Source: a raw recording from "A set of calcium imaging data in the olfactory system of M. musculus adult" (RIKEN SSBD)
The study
In vivo two-photon GCaMP imaging of sensory neurons, their axon terminals in glomeruli, and mitral/tufted cells in adult mice. The collection compares activity during nasal airflow (natural breathing, artificial sniffing or continuous flow) and during odors at several dilutions.

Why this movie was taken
One of many odor recordings, scanned as a narrow strip at about 28 Hz to follow single sniffs. The mouse is tracheotomized, with artificial sniffing at one cycle per 0.6 s (inferred). GCaMP3 (brighter when calcium rises) is in mitral/tufted cells, probably dendrites in glomeruli (inferred). Butyric acid 1:100 (inferred from the label) lasts 12 s; onset about 55 s is inferred from sampled trials of the series, not recorded. Both panels show the same 457 x 24 µm strip, 0.66 µm per pixel. Top: fluorescence. Bottom: blurred dF/F against 48-53 s; black no change, red to yellow to white increase, blue to cyan decrease. Frames are 0.108 s apart, each averaging 3 scans, from 48.0 to 75.9 s of an 81 s recording. No motion or bleaching correction.

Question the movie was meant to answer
Does calcium signal in the strip change around the odor period, where, when and in which direction, and does it follow the sniff cycle?

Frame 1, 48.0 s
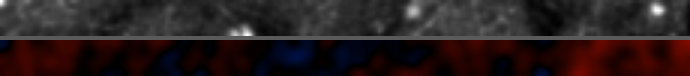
The strip probably crosses several glomeruli of the olfactory bulb, where mitral and tufted cells spread their apical dendritic tufts. In the mouse, sensory neurons sharing one odorant receptor converge on the same glomeruli and release glutamate onto these tufts. Depolarization and spikes then admit calcium, which GCaMP3 reports, while periglomerular and granule cells inhibit the output. Other work shows that airflow alone can drive this pathway, partly because sensory neurons are mechanosensitive, so sniffing can impose a rhythm before any odor arrives. The experiment asks how butyric acid, expected near 55 s, changes activity on top of artificial sniffs every 0.6 s: excitation, suppression or altered sniff-locking, glomerulus by glomerulus.

For now the tissue is in its pre-odor state. The dendritic neuropil gives dim, mottled fluorescence in broad patches with darker gaps, perhaps glomeruli and their borders. A few compact bright spots may be somata or thick dendrites seen in cross-section; their brightness could reflect strong expression as much as high calcium. Calcium signal is only weakly and unevenly off baseline, slightly raised toward one end of the strip and slightly lowered near the middle. This could be sniff-related, spontaneous or noise; one frame cannot separate them.

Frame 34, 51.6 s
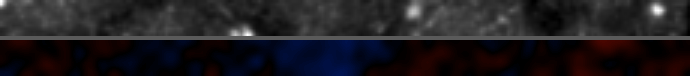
The mitral/tufted tufts are already following airflow before any odor: calcium rises and falls weakly but regularly, about once per 0.6 s artificial sniff, in the middle stretch, in the patch between the round bright spot and the dark gap, and in the neuropil around the isolated bright spot. The swings are only about 3-6% either side of the 48-53 s mean, so single frames look like noise, yet whole territories move together and repeat from sniff to sniff.

The middle stretch and the neuropil around the isolated spot run nearly opposite, with the middle leading by roughly 0.27 s, close to half a cycle. At 51.6 s the middle is therefore in its trough while the other is raised. Receptor-specific sensory input and local inhibition probably set these different phases; in other work olfactory bulb output neurons lock to the sniff without odor, partly because sensory neurons are mechanosensitive [PMC7378796]. Tissue movement is an unlikely cause, because territories move in opposite directions and the bright spots hardly shift. The far end and the bright streak show little rhythm. The compact bright spots stay bright throughout, so their brightness is not a brief calcium transient.

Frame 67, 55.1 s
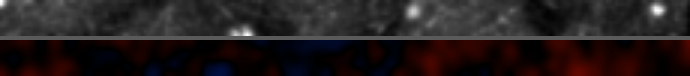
The mitral/tufted tufts show no odor response yet and keep pulsing with airflow: up to 55.1 s, about the inferred onset, the three rhythmic territories swing around baseline with the same size and timing as before. That cannot be read as insensitivity to butyric acid. Odor must first reach the epithelium, sensory neurons must transduce it through their cAMP cascade and drive the glomeruli, and GCaMP3 adds its own lag, so a response could still be developing.

The middle stretch still peaks about once per 0.6 s, for example near 53.1, 53.7, 54.3 and 54.9 s, with neuropil around the isolated spot close to its opposite phase. Each moment's pattern of weak rises and dips across the strip is therefore mostly a snapshot of where each territory sits in its sniff cycle. The steady amplitude and phase argue against slow drift and give a stable airflow-driven background on which an odor response can be recognised.

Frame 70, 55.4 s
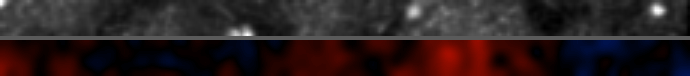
Mitral/tufted tufts in the patch between the round bright spot and the dark gap break out of their airflow rhythm, probably starting their first odor response. Their calcium dips slightly at 55.3 s, then rises within about 0.1 s to more than three times the usual sniff swing, and the raw neuropil brightens too. Their last airflow peak was at 55.1 s, so the next was due near 55.7 s; this rise comes about 0.3 s early. Its size and timing both favour butyric acid over an ordinary airflow peak. Such a quick, shared rise suits synchronous sensory input depolarizing many dendrites at once. The compact spots hold position, so tissue movement is an unlikely cause.

The other territories are still close to their airflow schedule. The middle stretch's weak rise comes when its next sniff peak is due, and the slight dip around the isolated bright spot is that neuropil's ordinary trough, so neither needs odor or inhibition from the rising patch. The far end is only marginally raised.

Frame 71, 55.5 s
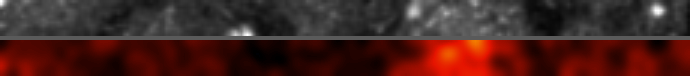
The patch of mitral/tufted tufts between the round bright spot and the dark gap is now clearly activating. Its calcium signal more than doubles within 0.1 s, now well above anything in the pre-odor frames, and its fine, granular neuropil brightens with it. A strongly raised core spans roughly 45-50 µm and a weaker rise extends over about 90 µm, ending near the dark gap. That is the scale of one mouse glomerulus, whose median effective diameter is about 78 µm [PMC12686850], and suits tufts receiving a joint glutamate volley from sensory neurons of one receptor type, with calcium still entering or GCaMP3 still catching up. Two stronger foci may be more strongly driven or better-labelled dendrites.

Other territories are beginning to follow. The far end and the bright streak, which barely pulsed with airflow, now rise above their pre-odor range, and neuropil around the isolated bright spot climbs out of its airflow trough to slightly beyond its usual sniff peak. The middle stretch stays within its airflow range. Input is thus reaching several glomeruli almost together, strongest and earliest in the first patch.

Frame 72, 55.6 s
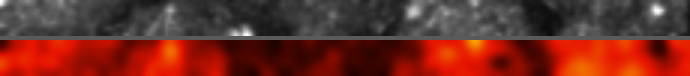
Mitral/tufted tufts in other glomerular territories now strongly join the first patch, about 0.1 s behind it. Calcium jumps across roughly 90-100 µm of neuropil around the isolated bright spot, beyond the dark gap, to match or exceed the first patch. The far end and bright streak climb too, over some 150 µm that may span more than one glomerulus, with a focus on the streak, possibly a dendrite, that also brightens in the raw signal.

The first patch has nearly stopped climbing, and the middle stretch rises only slightly, so this is not a strip-wide brightness change. The stagger probably reflects sensory neurons reaching threshold at different times as odor builds up within the sniff, or differing local inhibition; in juxtaglomerular cells, odor onset latency depends mainly on the associated glomerulus and varies over about 150 ms [PMC6397951]. The isolated bright spot itself barely changes fractionally, supporting a large static fluorescence.

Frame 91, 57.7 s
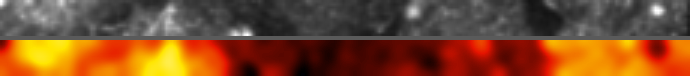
Butyric acid now recruits mitral/tufted tufts across most of the strip, and each sniff delivers a separate pulse, but glomerular territories diverge in how long they stay active. The middle stretch fires late and briefly: its calcium peaks near 56.1 s, strongest over about 60 µm where the raw neuropil also brightens, makes a smaller pulse at 56.6 s and a weaker one near 57.1 s, then sinks almost to baseline by 57.7 s. Its quiet at 55.6 s was therefore delay, not insensitivity. The first patch also pulses with shrinking height, near 56.1, 56.7 and 57.3 s, leaving small foci. The far end stays strongly raised with little rhythm, and the bright streak stays raised with clear pulses.

Neuropil around the isolated spot does not adapt over these sniffs: after its first rise it peaks near 56.3, 56.9 and 57.6 s, each time roughly 0.2-0.3 s after the first patch. So each inhalation excites the glomeruli in sequence rather than together.

With odor presumably still present, the fading in two territories could reflect sensory adaptation, presynaptic inhibition of sensory terminals or inhibition of the tufts by periglomerular or granule cells; bleaching would not spare the neighbours.

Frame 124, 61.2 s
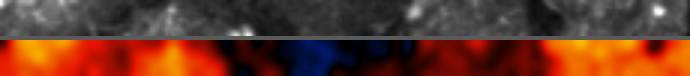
Butyric acid now drives a repeating sniff cycle at the flanks while the middle stretch falls silent. The bright streak, the first patch and the neuropil around the isolated spot each pulse about every 0.6 s, in a fixed order: the streak first, the first patch about 0.2 s later, and the isolated-spot territory another 0.15 s later. Before odor, the last two were only about 0.05 s apart, so odor has advanced the first patch within the sniff. The sensory volleys thus carry odor information in their timing as well as their size.

In the middle stretch, calcium slips below baseline from about 58.3 s, over a core that widens to roughly 45 µm with weaker patches beyond, and its pre-odor airflow rhythm almost disappears. Loss of both level and rhythm suits suppressed or adapted sensory drive better than bleaching or sniff phase. Lateral inhibition is possible, but imaging of glutamate elsewhere found that suppressed tufts usually receive less glutamate too [PMC8059884], and this movie does not report which applies.

The far end and streak stay strong until about 59 s, then decline by a quarter to a third; neuropil around the isolated spot loses about a fifth. The first patch settles to low but regular pulses. The paired losses beside bright spots at 60.1 s are a brief tissue shift, not inhibition.

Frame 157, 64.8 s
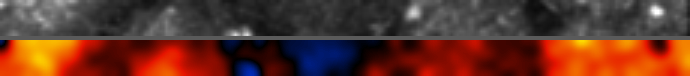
The odor response has settled into a sniff-paced plateau: mitral/tufted tufts in the flanking glomeruli are excited anew on every 0.6 s cycle, while the middle stretch stays weakly suppressed. Neuropil around the isolated bright spot keeps large, regular pulses and its sniff-averaged calcium falls only by roughly a tenth over 3.6 s, so sensory input probably continues, with adaptation or inhibition nearly balancing excitation there. The first patch also pulses every sniff, about 0.15 s ahead of that territory, at a steady height well below its first peak. Its rise at 64.2 s and fall by 64.8 s are one phase of this cycle, not a lasting reactivation. In the gaps, calcium falls back only part of the way, because GCaMP3 and calcium clearance are slow relative to the sniff.

In the middle, a core of roughly 40-50 µm stays below baseline at every sniff phase, with almost no rhythm and little deepening. That favours a lasting loss of drive over a sampling effect or rapid bleaching.

The far end and the bright streak now vary separately: the streak weakens after about 62.5-63.2 s, while the far end dims slightly and partly recovers by 64.8 s. With a weaker zone between them, this supports separate glomeruli. The small dip on the paired bright spots probably reflects slight tissue movement.

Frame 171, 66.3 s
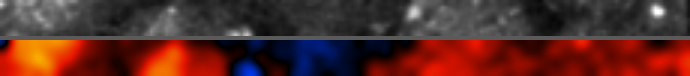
Sniff-gated volleys continue to pass through the glomeruli in sequence. Mitral/tufted tufts in the first patch peak near 65.1, 65.8 and 66.4 s, about 0.6 s apart, with raw neuropil brightness following, and fall back between as calcium is partly cleared. The 64.8 and 65.3 s moments lie on the falling side of such pulses, and 66.3 s is already on the rise of the next.

The bright streak leads, near 65.0, 65.6 and 66.2 s, about 0.2 s before the first patch. Neuropil around the isolated spot trails, peaking near 64.7, 65.3 and 66.0 s, about 0.15 s after the first patch's corresponding pulse, so its loss of elevation by 66.3 s is the ordinary trough rather than adaptation or inhibition. These steady offsets suit glomeruli whose receptors reach threshold at different moments of each inhalation, or whose local inhibition delays them differently.

The middle stretch's core stays below baseline in both high and low phases and shows almost no rhythm, favouring sustained suppression over a sampling-phase effect. Odor is presumably still present, before the expected end near 67 s.

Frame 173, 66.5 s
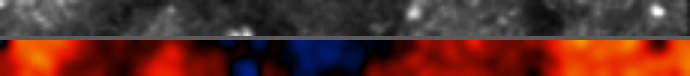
Mitral/tufted tufts around the isolated bright spot fire another of their regular, shared calcium pulses while odor is presumably still present. Their signal climbs from its trough at 66.3 s in two steps over about 0.2 s, across some 90 µm up to the dark gap, and the raw neuropil brightens too. A rise this fast and this wide suits a fresh glutamate volley from sensory neurons of one receptor type.

The first patch, beyond the gap, was already rising at 66.3 s, peaks at 66.4 s and is falling by 66.5 s. The isolated-spot territory thus trails it by roughly 0.1-0.2 s, the same lag as in the preceding sniffs. A lag this repeatable suits sniff-gated sensory input reaching threshold later here, or different local inhibition.

The streak, which leads both, is already falling and the far end eases slightly, so brightness is not changing strip-wide. The middle stretch stays below baseline through its neighbours' pulse, again consistent with sustained suppression.

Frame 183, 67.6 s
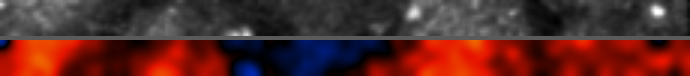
The glomerular sequence repeats, as expected if each sniff delivers a sensory volley that excites mitral/tufted tufts at different phases. The first patch falls by 66.7 s, pulses near 67.0 s, falls again and pulses at 67.6 s, when its raw neuropil brightens too. These peaks are about 0.6 s apart, fitting the artificial sniff. The last pulse is roughly a third larger than those before it, perhaps the first sign that conditions are changing in this glomerulus.

Tufts around the isolated spot still give a full-sized pulse at 67.2 s, stay high at 67.3 s after the first patch has dropped, and are low when it rises at 67.6 s. The streak is strongest near 66.8 and 67.4 s, before each first-patch pulse, though weaker than earlier. Differing receptor sensitivity or local inhibition could set these phases.

The middle stretch stays suppressed throughout. Excitation still present just after the inferred end near 67 s need not mean lingering odor: the first response began at about 55.4 s, so a 12 s exposure with the same delay would start to withdraw only around 67.4 s.

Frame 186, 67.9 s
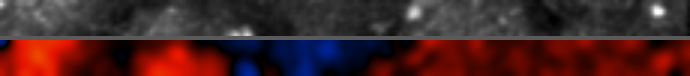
Odor withdrawal is now showing in some glomeruli. Mitral/tufted tufts in the first patch clear calcium after their 67.6 s pulse, falling in every frame to a weak residue by 67.9 s, with the raw neuropil dimming too. A shared decline over about 0.3 s, half a sniff cycle, is this patch's usual gap between sensory volleys, in which calcium is pumped out and buffered; GCaMP3 releases calcium slowly, so the underlying fall is probably faster still.

Neuropil around the isolated spot behaves differently. Its next volley is due here, but calcium rises only slightly at 67.7 s, to less than half its usual height, and then falls below its usual troughs by 67.9 s. Coming just over 12 s after the first odor response, this collapse suits sensory drive being withdrawn as odor leaves.

The far end drifts down and the streak stays almost flat, without a clear pulse so far, so their drive is weakening too but less abruptly. The middle stretch remains suppressed. Whether the first patch follows the same withdrawal cannot be told from an ordinary trough.

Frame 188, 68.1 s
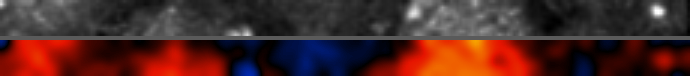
Mitral/tufted tufts in the first patch surge as odor is withdrawn, while their neighbours lose drive: this is an offset response. Their calcium is still low at 68.0 s, then jumps by 68.1 s from the round bright spot to the dark gap, with granular raw neuropil brightening across the patch, to well above any pulse of the preceding plateau. It comes about one sniff after the 67.6 s pulse, so the tufts are still paced by sniffing, and a rise within about 0.1 s suits a brief glutamate volley admitting calcium faster than it can be cleared.

Beyond the gap, tufts around the isolated spot sink to near baseline, below their usual troughs, rather than waiting for their normal turn. The streak and far end ease, and the middle stretch stays suppressed.

The surge comes about 12.7 s after the first odor response, close to the end of a 12 s exposure. Falling odor could release a very sensitive receptor from adaptation or saturation, or loss of activity in neighbours could lift inhibition; in other work some mitral/tufted glomeruli respond less to stronger odor than to intermediate odor [PMC11908152]. This movie cannot separate these causes.

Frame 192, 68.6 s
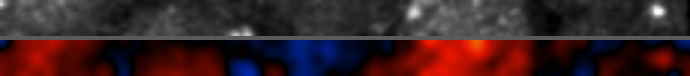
Butyric acid drive is ending in the flanking glomeruli while the first patch gives a strong offset pulse. In the first patch, mitral/tufted calcium peaks at 68.3 s at about twice its plateau height, is only slightly lower at 68.4 s and then falls, with the raw neuropil dimming too, a pulse still timed about one sniff after that at 67.6 s.

Tufts around the isolated spot no longer fire their large odor pulse. They give only a small rise near 68.4 s, shortly after the first patch, of about the size and timing of their pre-odor airflow swing, so sniff timing persists while the odor-driven part is lost. The bright streak loses signal in nearly every frame and is weak by 68.6 s, and the far end also eases but stays raised. Less odor-evoked sensory input best explains these losses.

The first patch, mostly weak during the plateau, now outlasts its neighbours; perhaps their decline relieves lateral inhibition, or its receptor responds better to the falling odor concentration. The middle stretch stays suppressed, so any such relief has not reached it.

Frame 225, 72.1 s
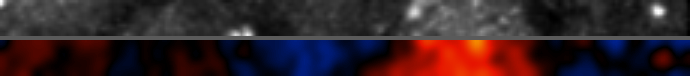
Strong excitation is now confined to one glomerular territory. Mitral/tufted tufts in the first patch fire a pulse every 0.6 s sniff, building until about 69.4 s and then holding near that height to about 71.2 s before easing slightly. These pulses are more than twice as high as during the odor plateau, with the same foci raised. Between them calcium falls to roughly half the peak, so the patch is driven afresh by each sniff rather than held continuously active. The bright streak returns to near baseline by about 69 s and the far end fades gradually.

Neuropil around the isolated spot goes back to small airflow-sized pulses around baseline: odor drive has left but sniff input has not. The first patch still leads it by about 0.15 s, as during odor, instead of the 0.05 s before odor. That timing favours residual butyric acid acting on a sensitive receptor, or a lasting change in the circuit, over plain airflow. Recovery from adaptation or relief of inhibition could then enlarge each volley.

The middle stretch stays below baseline and has not regained its airflow rhythm, although most other excitation has faded. Continuing inhibition or slow recovery of its sensory input could explain this; slow drift or bleaching could add to the lower level but not erase the rhythm.

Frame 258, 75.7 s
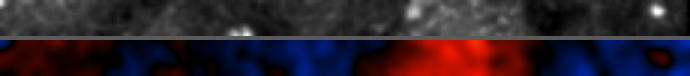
Mitral/tufted tufts in the first patch remain the only strongly active group, roughly 8 s after the inferred odor end, but their drive is starting to ease. They still pulse with every 0.6 s sniff; pulse peaks hold until about 73.6 s, then shrink by about a fifth by 75.4 s, and the troughs fall too, so the decline is real and not a matter of sniff phase. The same foci are still highest. Such slow decay suits residual butyric acid clearing from the mucus around sensitive sensory neurons, or lasting depolarization of the glomerular network. In other work some glutamate inputs to mitral/tufted tufts also return slowly after odor [PMC8059884].

Beyond the dark gap, tufts around the isolated spot keep small airflow-paced swings while their mean slips into a shallow deficit over most of their territory by 74.5-75.7 s. Lateral inhibition from the first patch or reduced excitability after strong firing could cause this. However, the middle stretch also stays low, with at most a faint rhythm, and the streak's surroundings hover at or below baseline, so bleaching or a small focus change may contribute to the lower means. The far end keeps only a weak, fluctuating elevation.

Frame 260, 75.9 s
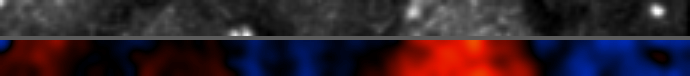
Mitral/tufted tufts in the first patch are still receiving phasic drive roughly 9 s after the inferred odor end. Their calcium drops across the whole patch to a trough at 75.8 s, then rebounds by 75.9 s to slightly above its 75.7 s level, with the granular raw neuropil dimming and brightening in step. The previous pulse peaked near 75.4 s, so this rebound comes when the next sniff volley is due on the 0.6 s cycle. Its pace and lead resemble the earlier sniff-gated pulses and suit fresh sensory input, driven by residual butyric acid or partly by airflow; the movie ends before this pulse reaches its peak.

The far end strengthens over both steps, and tissue around the streak shifts from mixed signal to weakly above baseline, so the first patch's dip was not strip-wide dimming. The middle stretch and the tufts around the isolated spot stay below baseline through dip and rebound, consistent with lasting suppression or uncorrected bleaching, which this interval cannot separate.

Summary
Olfactory sensory neurons sharing one receptor converge on the same glomeruli and release glutamate onto mitral/tufted tufts. GCaMP3 reports the resulting calcium, while local interneurons limit excitation. Before odor (48-55 s), three territories already pulse weakly with each 0.6 s sniff, the middle stretch nearly opposite to the isolated-spot neuropil. At 55.4-55.5 s the patch between the round bright spot and the dark gap activates, with a core of 45-50 µm and a weaker rise over about 90 µm. The far end, streak and isolated-spot neuropil follow within about 0.1-0.2 s, and the middle stretch peaks at 56.1 s. The middle gives a few shrinking pulses, then falls below baseline from about 58.3 s and loses its rhythm. The streak, first patch and isolated-spot neuropil pulse on every sniff, in that order. From 67.6-68.3 s, just over 12 s after the first response, the flanks lose their odor drive while the first patch surges to pulses more than twice its plateau height. It alone remains strongly active at 75.9 s, still pulsing. Three other trials in this field repeat these main events.

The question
The movie answers it well. Calcium rises from 55.4-55.6 s in several glomerulus-sized territories, falls below baseline in the middle stretch after a brief burst, and changes again at the expected odor end (67.6-68.3 s). It follows the sniff cycle: the first patch and isolated-spot neuropil repeat every 0.60 s before, during and after odor, although no airflow trace is shown and the cycle length is inferred. Odor changes amplitude and timing: the first patch leads the isolated-spot neuropil by about 0.05 s before odor and 0.15 s during and after it. The middle's dip is shallow, and focus change or bleaching may add to it, but they would not remove its rhythm, and the level is restored at the start of the other trials. Without blank air, the movie cannot prove that butyric acid itself, rather than another part of the odor delivery, caused the changes.

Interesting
1. The first patch responds earliest, weakens during odor, then surges when odor ends (55.5, 68.1, 75.9 s). It keeps its odor timing afterward, which favours residual odor on a sensitive receptor, released from saturation, adaptation or inhibition, over plain airflow. The surge is certain, its cause is not. Vary odor duration and dilution, record odor concentration, and image sensory terminals alongside tufts.

2. The middle stretch switches from airflow pulsing to a brief burst, then to suppression without rhythm that outlasts the odor (52.5, 56.1, 66.3, 75.9 s). Sensory adaptation, presynaptic inhibition or inhibition of the tufts could cause this; in other work suppressed tufts usually also receive less glutamate [PMC8059884]. I am confident of the switch, not its mechanism. Image glutamate and calcium together, then block GABA receptors locally.

3. Odor reorders the glomeruli within each sniff: the streak leads the first patch by about 0.2 s, and the isolated-spot neuropil follows 0.15 s after the first patch (64.8-67.4 s). The lag to the isolated-spot neuropil is stable across the odor period and in three other trials, so timing could carry odor information. Receptor sensitivity or local inhibition could set it. Align all 28 Hz scans to recorded airflow and vary sniff rate and concentration.

